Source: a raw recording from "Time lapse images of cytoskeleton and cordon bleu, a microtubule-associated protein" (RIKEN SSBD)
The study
The authors ask how microtubules affect condensate formation and actin assembly by Cobl (cordon-bleu), an actin nucleator at epithelial junctions. They combine recordings of cells with assays on purified proteins.

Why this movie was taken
It belongs to a set of cell-free actin polymerization assays that includes actin alone and actin with microtubules but no Cobl. Here 1 µM rabbit skeletal muscle actin, mixed in as monomers, is combined with 100 nM full-length mouse Cobl and 8 µM taxol-stabilized microtubules (concentrations from the general protocol). Grey is actin, 20% labelled with Alexa Fluor 488; Cobl and microtubules are present but not imaged. TIRF shows only what lies near the glass, which is coated with inactivated myosin to tether filaments; the buffer contains 0.5% methylcellulose. Room temperature; one field, 82 µm wide (0.16 µm per pixel); 91 frames, 10 s apart, 0 to 15 min. The delay from mixing to the first frame is unknown. Contrast is fixed within this movie, so brightness cannot be compared with others; there is no bleach or drift correction.

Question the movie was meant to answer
How does actin assembly proceed over time when Cobl and microtubules are both present?

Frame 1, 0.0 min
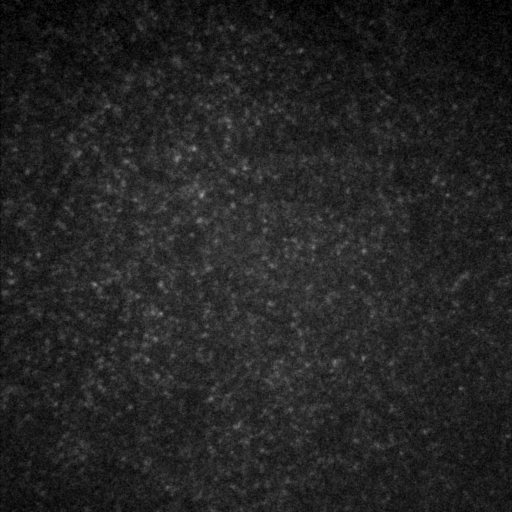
Purified actin is being given the chance to assemble with no cell around it. Monomers must first form an unstable nucleus of about three subunits, the slow step; after that the filament grows quickly, mainly at its barbed end, at roughly 10 subunits per second (about 1.5 to 2 µm per minute) at 1 µM in other work. Cobl bypasses the slow step by gathering monomers on its three WH2 domains, although Cobl has also been reported to sever filaments and sequester monomers, depending on dose. The taxol-stabilized microtubules, unseen here, could concentrate Cobl along their lattice, activate it or hold it away from actin; the movie asks which outcome follows. Inactivated myosin and methylcellulose keep filaments near the glass.

At this point most actin seems to be unassembled or in very short pieces: the labelled protein forms a dim haze with many small specks, and no clear long filaments. The specks may be newly nucleated filaments, actin held in Cobl clusters or monomers stuck to the surface; one frame cannot separate these. A few faint elongated streaks, one about 3 µm long, may be early filaments or actin lying along microtubules. Because the mixing delay is unknown, nucleation may already have begun.

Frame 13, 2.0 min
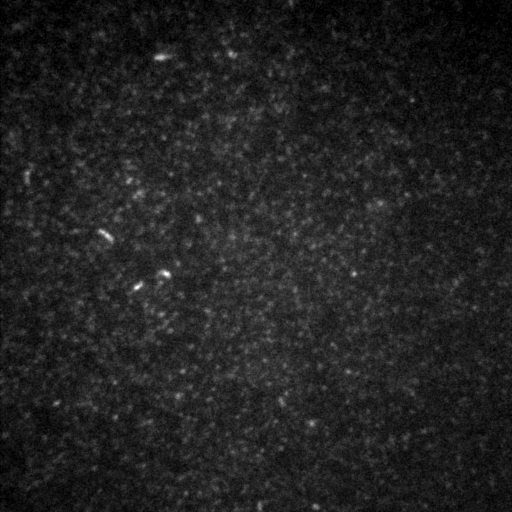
Actin filaments or small bundles are now present, but most seem to have assembled in solution and then been caught at the surface, probably by the inactivated myosin. One is absent at 0 min, bright and already 2–3 µm long at about 0.2 min, and about 3 µm at 0.3 min. Growth at the expected rate would add only about 0.3 µm in 10 s, so it probably landed rather than grew in place. It then swings and bends slightly, as if loosely tethered, yet does not clearly lengthen over the next 1.7 min, when about 3 µm might be expected. Shorter pieces of 1–2 µm arrive from just before 1 min; some pivot, and one seen at 1.7 min is gone by 2 min, so attachment is reversible.

Growth may be held back by scarce free monomer or blocked ends; Cobl binding or severing could contribute, but this movie alone cannot say. The specky haze persists, and the faint 3 µm streak noted earlier neither brightened nor grew, making a growing filament less likely. No alignment hints at hidden microtubules.

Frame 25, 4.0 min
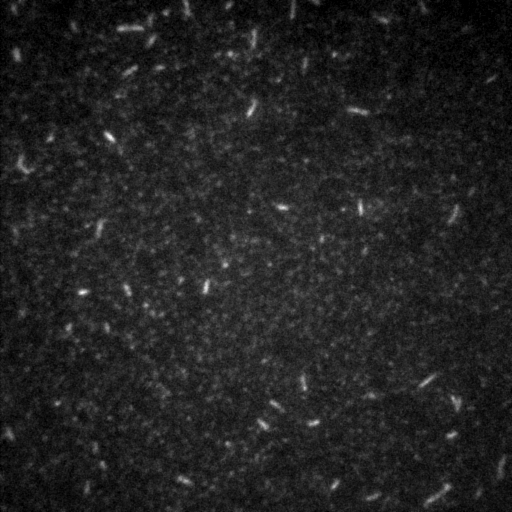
Actin filaments are now accumulating quickly at the surface: roughly five are distinct at 2 min and about 40 at 4 min, most of the gain coming after 3 min. They usually appear already 2–3 µm long within one or two frames, so capture from solution still explains them better than growth from points on the glass. The accelerating arrivals suggest that the pool of filaments in solution is itself expanding, although lengthening could also make filaments easier for methylcellulose and myosin to hold.

Individual filaments barely elongate once held. The filament tracked since 0.3 min still pivots at about 3 µm, and another, held since about 2.7 min, also stays near 3 µm. The longest now reach 4–5 µm, so some elongation probably occurs before capture. Many short filaments would fit Cobl nucleating, severing or blocking ends, but the Cobl-free controls are needed. Their scattered orientations still reveal no shared microtubule tracks.

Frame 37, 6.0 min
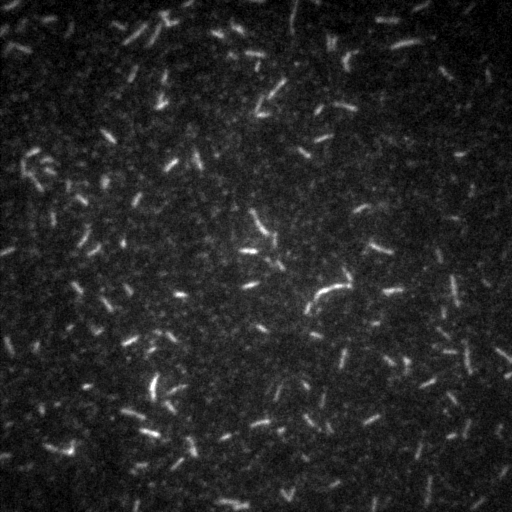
Filaments keep moving from solution to the surface, and the captured population has more than doubled, from about 40 at 4 min to just over 100. Growth at the glass contributes a smaller share, and it differs between filaments. Several held ones keep their length, including the filament tracked since 0.2 min at about 3 µm. Others lengthen slowly: one near the top goes from about 3 to 4 µm between 4 and 6 min, and one below and right of centre from about 2.9 to 3.4 µm between 5 and 6 min. That is roughly 0.5 µm per minute, well below the expected rate, so monomer may be scarce or ends partly hindered.

The longest filament, about 6 µm and unusually bright, was absent at 4.8 min and nearly full length at 5 min, too fast for ordinary growth. It is probably a captured bundle, though end-to-end annealing cannot be excluded. Short pieces then sit at its ends while its main segment stays the same length, which fits pieces arriving better than breaking off. Elsewhere, short pieces gather in loose chains and clusters, perhaps crowded by methylcellulose or joined through Cobl or hidden microtubules. The speckled haze looks weaker, fitting monomer use or bleaching. Orientations remain mixed, without clear microtubule tracks.

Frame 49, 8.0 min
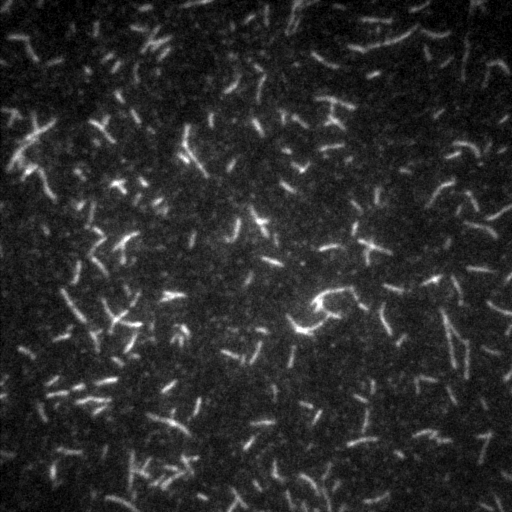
Captured filaments are now meeting and joining into larger assemblies, while the surface population still rises, from just over 100 to roughly 150–170. The central bundle shows how: short pieces gather beside it by 6.7 min, lie roughly parallel by 7.7 min and form a second curved strand by 8 min, while its original segment remains about 6–7 µm. Near the upper edge, a filament of about 5 µm suddenly spans 8–9 µm at 6.7 min and keeps that length; by 8 min another piece touches its end, giving a kinked structure over 12 µm long. The first step took 10 s, far too fast for growth, and has lasted, so annealing or a long overlap fits.

Slow elongation also continues on some filaments. The one near the top reaches about 5 µm by 7.3 min and then stops, and the one below and right of centre reaches about 4 µm; another, right of centre, stays at about 3.9 µm. X, T and Y shapes appear and rearrange within 20 s, which fits loose crossings; no Arp2/3 complex is listed to make true branches. Methylcellulose crowding can bundle actin by itself [PMC2443286], while Cobl or hidden microtubules could also link filaments. Orientations still reveal no clear microtubule tracks.

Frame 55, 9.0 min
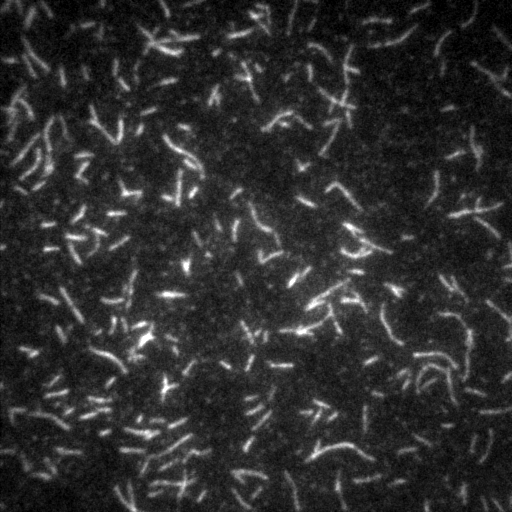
Actin filaments keep joining into longer assemblies, and contacts differ in how long they last. The kinked structure near the upper edge, over 12 µm long at 8 min, has shed its end piece, so that contact was loose; the remaining filament is still 8–9 µm, the length it took on at 6.7 min, so its earlier join has held for over 2 min, as annealing or a stable overlap would. The curved strand on the central bundle, by contrast, has straightened and rearranged. A small V of two short filaments repeatedly narrows and reopens, then closes into one bright rod, as expected if methylcellulose crowding or weak crosslinks pull filaments side by side. Cobl or hidden microtubules could contribute.

The visible filament length rises by about a quarter over this minute, so capture and slow growth continue alongside the joining. A filament of about 6–7 µm at the left gains and loses partners without changing length, whereas one right of the central bundle extends from about 5 to 7 µm. That fits the expected barbed-end rate, although an attached piece could look the same. Longer filaments now bend into arcs, some nested, and no straight shared tracks reveal microtubules.

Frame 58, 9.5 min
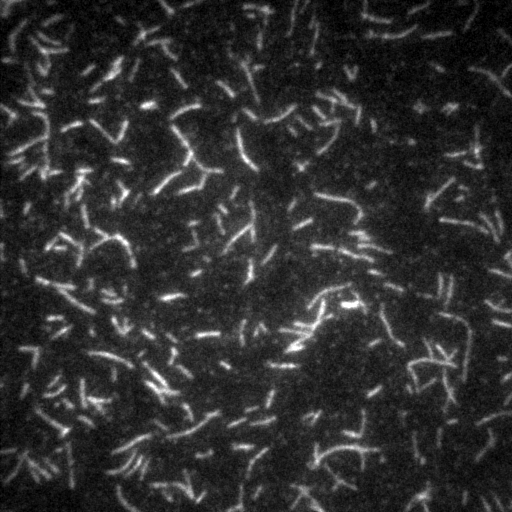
Captured filaments are now linking through ends and crossings into small open networks, and many of these joints remain weak enough to rearrange within seconds. Upper left of centre, an S-shaped filament of about 9 µm with a short partner straightens, kinks, then becomes part of a branched chain reaching about 12 µm. Growth would add only about 1 µm in 30 s, so neighbours must have joined. Below it to the left, a forked filament meets another tip to tip, then forms a continuous arc; the brighter stretch suggests side-by-side overlap, though annealing is possible.

Bonds also fail: a V of filaments near the left collapses into a tangle with other pieces, then reopens, and the nested arcs become a crossed cluster. Such turnover fits methylcellulose crowding or weak crosslinks better than permanent branches; Cobl or microtubules may contribute. The filament right of the central bundle stays near 7 µm, so its earlier lengthening has not clearly continued. Visible filament length rises by nearly a tenth in this half minute, so actin keeps accumulating while it rearranges.

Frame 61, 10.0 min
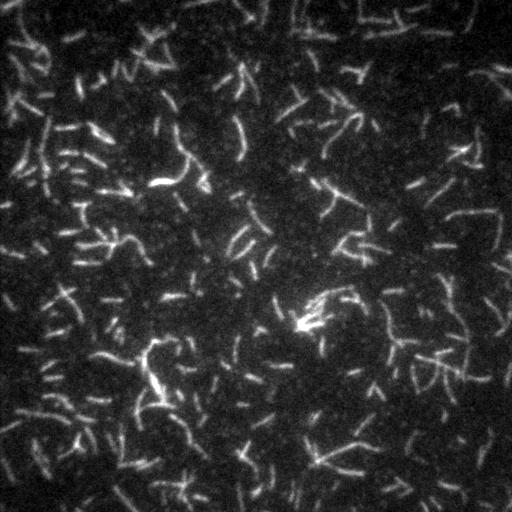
Side-by-side zippering is prominent now: captured filaments are packing into thicker bundles faster than they could grow. Left of centre below mid-field, two crossing filaments collapse into one bright rod by 9.8 min. By 10 min the rod joins a hooked strand and a neighbouring filament, making an assembly well over 10 µm long. Expected growth would add only about 1 µm. Pieces around the central bundle likewise converge into a compact fan, and a V of filaments at upper left folds almost shut.

Other contacts still exchange. The branched chain noted earlier straightens at 9.7 min, then loses distal pieces while a curved filament swings in and by 10 min meets its side, making a three-armed junction. Its bright outer stretch suggests overlap. The filament right of the central bundle becomes forked at its lower end, so partners were added there. A gently curved filament above mid-field stays near 7 µm. Methylcellulose crowding could drive this bundling, with Cobl or microtubules possibly contributing. Total visible filament length still creeps up, by several percent in half a minute.

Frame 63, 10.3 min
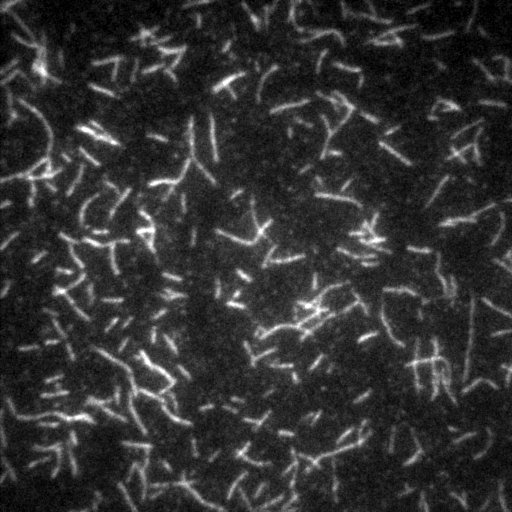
Bundling is proving readily reversible: two of the thickest assemblies come apart within 20 s. The compact central fan unfolds through a bright strand at 10.2 min into a thinner open chain about 18 µm long, a redistribution of existing filaments rather than growth. The bright rod and hook below it to the left separate into two strands, then thinner kinked chains. In the branched chain at upper left, a short piece splays from the bright outer stretch, supporting overlap there, while its three-armed junction persists.

Zippering continues elsewhere: near the top, left of centre, two parallel filaments at 10.2 min merge into one bright rod by 10.3 min. The gently curved filament above mid-field shifts and straightens but stays near 7 µm. Bundles that form and loosen this fast suggest weak attraction, probably methylcellulose crowding opposed by thermal motion; transient Cobl or microtubule links remain possible.

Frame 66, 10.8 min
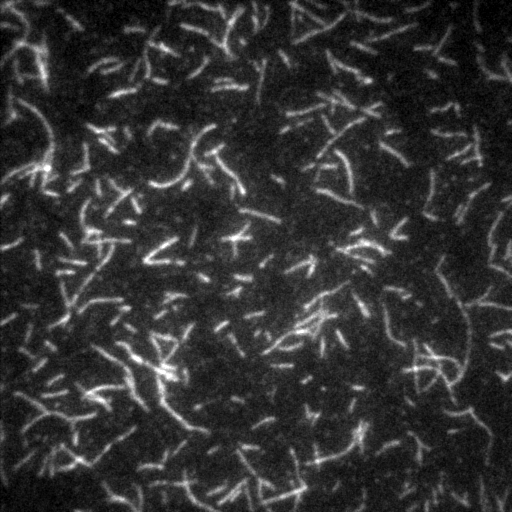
Filaments keep trading partners faster than they can grow. On the right, a straight filament of about 14 µm bows within 10–20 s, then appears to meet a shorter neighbour tip to tip, giving a smooth arc of roughly 20 µm by 10.8 min. Lower down, near the right edge, a curved filament of about 6 µm gains a piece between 10.7 and 10.8 min and its main strand now spans about 10 µm. Growth would add only about 1 µm, so joining must account for most of both; annealing or a short overlap would look alike.

The three-armed junction at upper left holds its place. Its two bright arms form an S-shaped strand of about 15 µm, no longer than before; the third is still attached at 10.7 min and at 10.8 min is dim and confused with pieces crossing it. A junction of filaments that lasts while its arms swing suggests a crossing held at the glass rather than a passing contact. The rod zippered near the top by 10.3 min has splayed, leaving two pieces side by side.

Elsewhere the opened chains below left of centre separate further, then collapse with short pieces into a dense knot. Methylcellulose crowding still explains this reversible packing; a Cobl or microtubule contribution remains unresolved. Total visible filament length rises by about 7% meanwhile.

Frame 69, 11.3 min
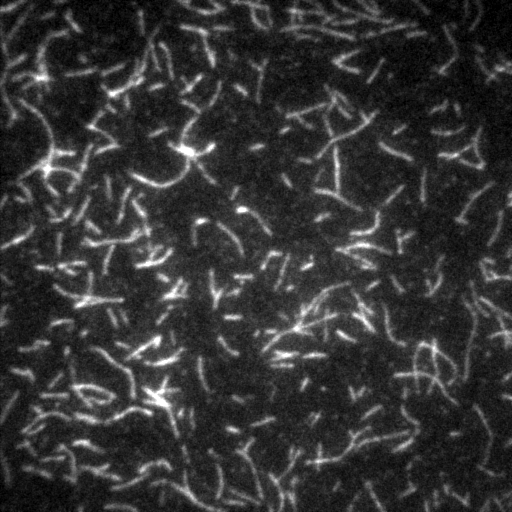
Captured filaments keep exchanging weak contacts, and the long arc on the right shows how temporary they are. Its tip-to-tip extension is gone, leaving a strand of about 15 µm, close to its length before joining. A short overlap or loose contact therefore explains the 20 µm arc at 10.8 min better than annealing, which should have held. The join near the lower right edge does hold: that strand keeps its 10 µm length after shedding a side piece, so at least one contact behaves like annealing or a stable overlap.

The three-armed junction at upper left becomes a star. A neighbouring filament lies across it by 11.0 min, and by 11.3 min it is a bright hub with several arms, probably from overlap at the crossing, still at the same spot and with its third arm in place. Left of centre, a V opens into a chain of about 17 µm at 11.0 min, leaves behind a bright rod of roughly 6–7 µm at 11.2 min, then bends and splays.

Near the top, several filaments now lie roughly parallel without fusing. Methylcellulose crowding could align them; a shared hidden microtubule cannot be excluded, but nothing shows one. Visible filament length keeps rising slowly.

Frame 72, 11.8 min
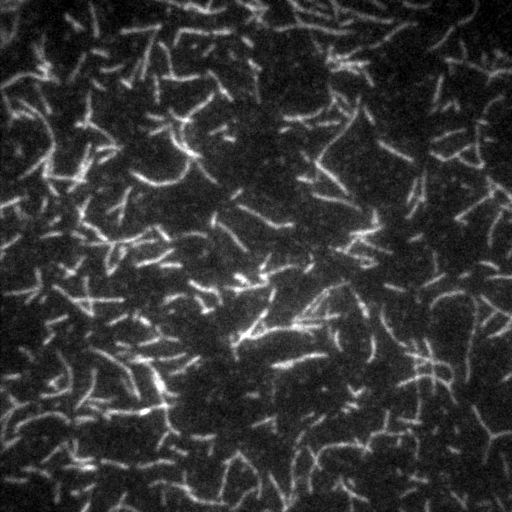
Captured actin keeps rebuilding from the same pieces, with weak contacts making and breaking faster than filaments can grow. Isolated filaments set the baseline: one just above centre stays near 6 µm, while its neighbour goes from about 6 to 9 µm in the last 10 s, acquiring a kink, so a short piece probably joined. On the right, the 15 µm strand regains a curved partner at its upper end and again spans about 20 µm, supporting repeatable loose contact.

Below left of centre, the dense knot fans into short parallel and crossing filaments, then repacks into a thick rod with a strand meeting its side. A kinked filament of about 11–12 µm touches this cluster and comes free at roughly the same length. The star's bright hub loosens into strands overlapping lengthwise, while its curved lower arm barely moves, probably tethered by myosin. Methylcellulose crowding still suffices; Cobl's or microtubules' contribution stays unresolved.

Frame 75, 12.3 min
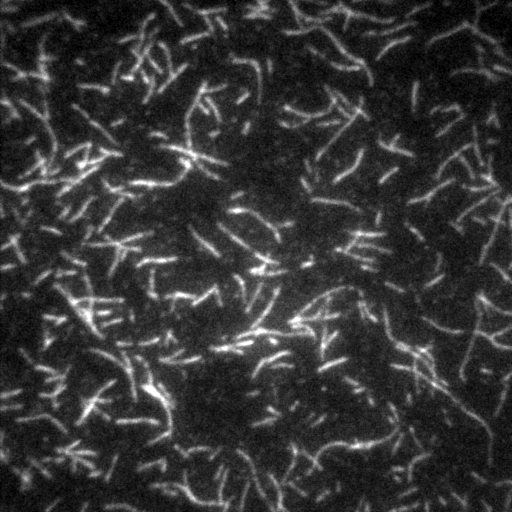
Captured actin keeps swapping end and crossing contacts, with little change in overall abundance. Right of centre in the upper half, a kinked strand parts at its bend by 12.0 min into pieces of about 10–12 and 7 µm; the shorter one then swings round, so the kink was a loose contact between two filaments. The 20 µm arc on the right loses its curved partner again.

Joining happens just as fast. At lower right, a filament seen separately at 12.0 min meets the crossed cluster by 12.2 min, forming a strand of roughly 24 µm. The 6 µm filament just above centre suddenly spans nearly 12 µm as its end meets short pieces. Growth would add under 1 µm in either step.

The star's lower arm now flattens and contacts pieces at its tip, so it is held more loosely than I suggested at 11.8 min. Methylcellulose crowding still suffices to explain this; Cobl or microtubule links remain possible.

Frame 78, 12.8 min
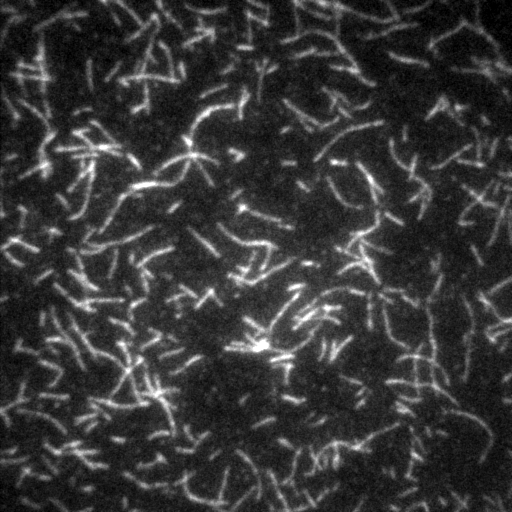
Captured filaments keep exchanging partners while the network slowly fills in: visible filament length is now roughly a third greater than at 10 min, too gradual to stand out beside the reshuffling. The star's lower arm, which only touched pieces at its tip at 12.3 min, meets a separate filament of about 6–7 µm by 12.7 min. By 12.8 min the two look like one strand of about 20 µm; a brighter stretch along the arm suggests side-by-side overlap, and growth would add under 1 µm.

The roughly 24 µm strand at lower right does the opposite. Its outer part comes free as an arc of about 12 µm, confirming that the junction was loose. Below centre, short filaments stack into parallel rods by 12.5 min, then converge on a dense node with splayed ends.

An isolated filament left of centre bends sharply and restraightens at about 6 µm, suggesting little growth at its ends. Methylcellulose crowding remains sufficient; Cobl or microtubule links are still possible.

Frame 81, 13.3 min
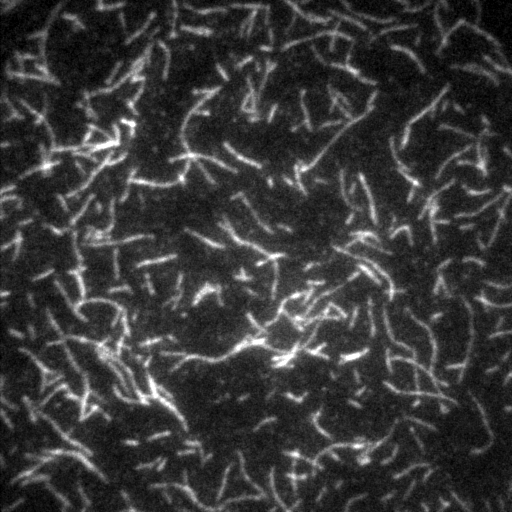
Captured filaments still exchange partners with little growth of their own, but not every contact is equally short-lived. The star's lower arm loses its added filament by 13.2 min, along with the bright stretch where they lay together, and keeps its own length of about 12 µm; this confirms the side-by-side overlap. Its crossing point, by contrast, has held in place since the junction formed at 10.0 min, while the arms swing around it. That fits filaments pinned where they cross, perhaps by myosin on the glass; a Cobl or microtubule link is possible but untested.

At lower right, the arc rejoins its former partner by 13.0 min, spanning about 24 µm, and is free again by 13.2 min, so the same contact can reform. The dense node below centre opens into a chain, while crossed filaments at lower left align into a loose parallel array. The isolated filament left of centre bends and restraightens at about 6.5 µm, and another well below centre has stayed near 4.5 µm since 8 min; one at the left edge lengthens from about 3.3 to 4.1 µm between 10.7 and 13.3 min. End growth is therefore slow and uneven. Visible filament length still rises by a few percent.

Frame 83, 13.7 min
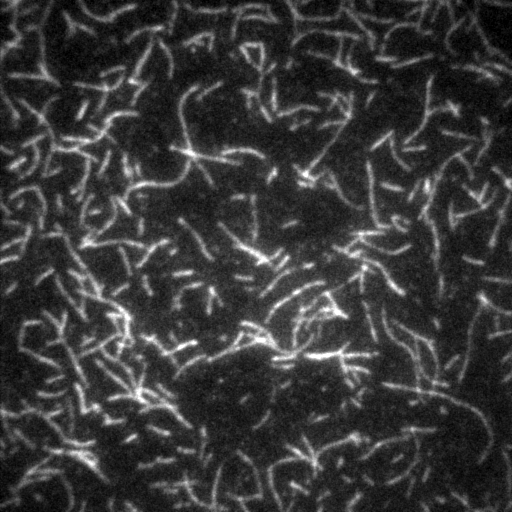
Captured filaments keep joining and parting far faster than actin can polymerize. The star's lower arm meets neighbours end to end by 13.5 min, forming a bent chain of about 35 µm that breaks up within the next 10 s. The arm is left at roughly 12–14 µm, so it gained at most a short piece.

At lower right, the arc again rejoins its partner, giving a strand of about 24 µm. The same pair has now joined and parted repeatedly, which fits weak attraction between neighbours held close together better than annealing. The bright tangle at upper left loosens into thinner strands, while pieces on the right link into a chain of about 26 µm.

The star's crossing point still holds, and a filament beside it swings in to touch its right arm, staying near 7 µm. Overall abundance barely changes. Methylcellulose crowding still suffices; a Cobl or microtubule contribution remains unresolved.

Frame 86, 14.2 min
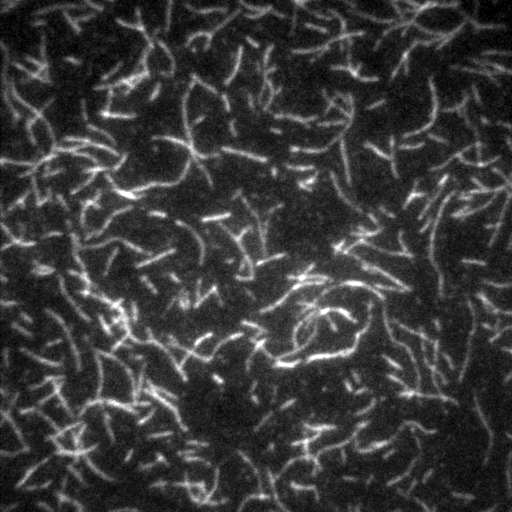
Captured filaments keep remodelling from largely the same stock, and the star's pinning point and weak tips now behave very differently. Its crossing stays in place while the lower arm curls into a hook by 13.8–14.0 min, then swings back out and meets a short bright rod at its tip by 14.2 min. That fits a filament held at the crossing but free to fluctuate elsewhere, so the earlier end-to-end contact left it unattached.

The lower-right pair, joined at 13.7 min, is already apart by 13.8 min and stays apart through 14.2 min, so that contact lasted under 20 s. Below and right of centre, strands link around the older tangle into an open loop about 18 µm across, too quickly for growth. Nearby to the left, the long chain breaks while a V of two rods opens into a cross.

A separate filament left of centre bends yet stays at 8–9 µm. Total visible filament length rises only a few percent; methylcellulose crowding and thermal motion suffice, with Cobl's or microtubules' role unresolved.

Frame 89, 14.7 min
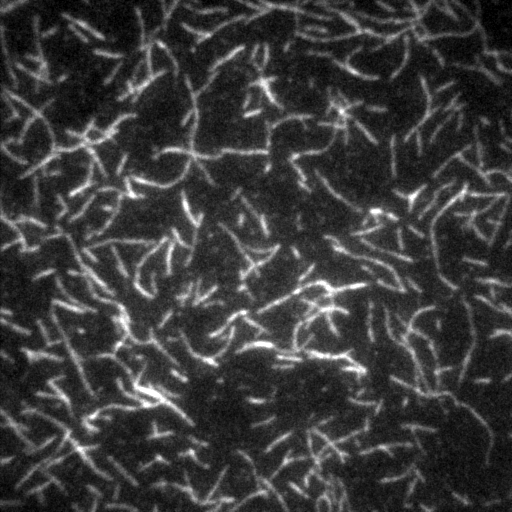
Captured filaments keep changing partners at their free ends, while the star's crossing stays in place as all its arms rearrange. Its right arm meets the neighbouring filament of about 7 µm and by 14.7 min spans about 12 µm, and its upper arm gains a side contact. Its lower arm shifts off the short bright rod it was touching. This again fits a pinned crossing with loose tips.

The open loop below and right of centre breaks by 14.3 min, and its upper strand later straightens, so the loop was a chance chain of weak contacts. The lower-right pair is still apart at 14.3 min, rejoins by 14.5 min at about 24 µm and remains in contact, now kinked at the join, at 14.7 min. At lower left, a curved filament of roughly 11 µm becomes a straight strand of about 15 µm; growth would add only about 1 µm, so a piece probably joined or overlapped.

Visible filament length rises only slightly in this half minute. Methylcellulose crowding still suffices, and only the controls can show what Cobl or microtubules add.

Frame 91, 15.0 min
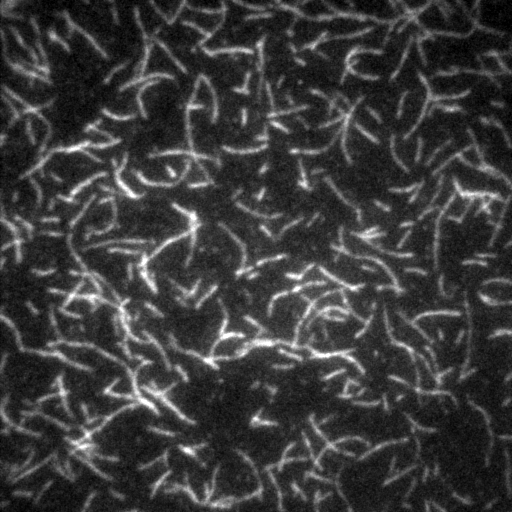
Captured filaments keep reshuffling to the last frame, with the star's crossing still in place as its contacts change. Its right arm parts from the 7 µm neighbour by 14.8 min, and its upper arm swaps its side contact for a hooked partner at its tip. The lower-right pair stays joined at 14.8 min but is apart again by 15.0 min.

Just below the star, separate filaments and short rods gather into a bent, partly bright chain of about 20 µm. Lower down, neighbouring bundles link into a strand of roughly 30 µm by 14.8 min that persists at 15.0 min. Growth would add under 1 µm, so these are assembled from existing pieces.

Over 15 min, then, short filaments mostly accumulated from solution and formed a dense, loosely connected network. Some captured filaments elongated slowly, at most about half a micrometre per minute, while others kept their length for minutes. Most contacts were brief, though a few joins and the star's crossing lasted. Weak methylcellulose crowding probably drives the packing. No microtubule tracks emerged, and whether Cobl or microtubules changed nucleation, length or bundling needs the controls.

